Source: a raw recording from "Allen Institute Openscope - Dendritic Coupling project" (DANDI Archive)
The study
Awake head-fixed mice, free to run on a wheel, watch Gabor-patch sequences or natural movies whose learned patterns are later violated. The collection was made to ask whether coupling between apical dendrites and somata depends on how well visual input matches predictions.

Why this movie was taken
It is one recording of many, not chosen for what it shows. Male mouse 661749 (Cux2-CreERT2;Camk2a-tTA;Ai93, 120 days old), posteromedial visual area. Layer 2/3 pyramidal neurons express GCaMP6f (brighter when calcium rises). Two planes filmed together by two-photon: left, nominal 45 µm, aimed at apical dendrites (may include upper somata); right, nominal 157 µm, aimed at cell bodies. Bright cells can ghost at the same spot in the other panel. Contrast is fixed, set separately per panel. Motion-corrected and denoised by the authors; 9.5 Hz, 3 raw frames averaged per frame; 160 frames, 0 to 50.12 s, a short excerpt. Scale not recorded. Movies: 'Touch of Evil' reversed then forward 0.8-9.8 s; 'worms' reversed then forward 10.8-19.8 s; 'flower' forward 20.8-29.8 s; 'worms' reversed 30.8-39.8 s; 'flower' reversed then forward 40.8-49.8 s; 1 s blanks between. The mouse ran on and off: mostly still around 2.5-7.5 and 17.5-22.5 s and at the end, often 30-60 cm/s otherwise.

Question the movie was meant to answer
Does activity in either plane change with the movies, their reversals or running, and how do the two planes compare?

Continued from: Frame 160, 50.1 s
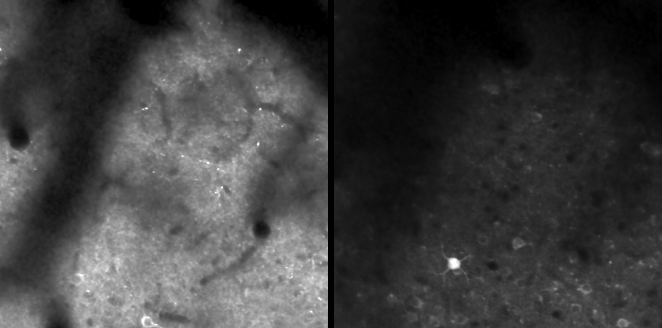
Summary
Layer 2/3 pyramidal neurons combine input to their superficial tufts with drive near the soma, and GCaMP6f reports the calcium that spikes or local dendritic events let in. Here activity was sparse, with about twenty brief deep events. The strongest were a neuron beside the filled cell near 1.3 and 21.1 s, an upper one at 8.2 s, and two lower ones at 23.3 and 26.8 s that fired again, more weakly, at 47.0 and 44.3 s. Weaker events included elements at 17.0-18.6, 29.3 and 30.0 s. All lost most of their signal within about a second. The indicator-filled neuron loaded its basal dendrites at about 30.9 and 41.0 s, fitting back-propagating spikes. Low shelves about 3 s before and after bursts are probably denoising, not firing.

In the shallow plane, separate fibres and puncta gained and lost calcium. A curved string brightened near 3.2, 28.7, 35.9 and 40-44 s. A mid-field row was lit from the start, faded over several seconds, reloaded near 38 s and dimmed through 50.1 s.

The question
This movie answers only partly. No deep burst marked the probable mid-clip switches near 15.3 and 45.3 s, so no reversal response appeared. Running had no visible effect: neuropil in both planes varied by only about 2-3% and did not follow speed, nor did the rate of brief events in either plane. The films are a better candidate. Deep bursts fell near four of five film onsets (1.3, 20.8-21.1, 30.9 and 41.0 s), somewhat more than chance, though different cells took part and none joined every time. Three lower-field cells fired only during 'flower', twice each. Both patterns were noticed afterwards and rest on few events. The planes differed: deep bursts were brief, while some shallow fibres stayed active for many seconds, although shallow puncta also flashed briefly. No tuft could be matched to its soma, so coupling is untested. Few repeats, ghosting and denoising limit the comparison.

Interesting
1. The mid-field row held calcium from about 38 to 50 s, across a blank and far longer than any deep burst. This could mean repeated spiking or sustained input. I am fairly sure of the persistence, which exceeds the roughly 3 s that denoising can add, but not of the cause. Faster imaging of sparsely labelled, traced neurons, with glutamate or voltage indicators, would separate these.

2. Three lower-field somata fired only during 'flower': one at 23.3 and 47.0 s, and two roughly together near 27 and 44.4 s. They may prefer particular scenes, even when played backwards, or this may be chance. Confidence is low. Aligning many repeats to film content, forward and reversed, would test it.

3. The filled neuron still produced two large dendritic calcium events. Its dendrites cleared quickly, but its soma took about 6 s, longer than denoising explains. Its indicator-filled nucleus suggests overload, and excess buffering may prolong the somatic tail. I am confident of the two events, less of the mechanism. Targeted electrical recording with imaging of undenoised frames, compared with ring-shaped neighbours, would show whether its firing or its calcium handling is unusual.

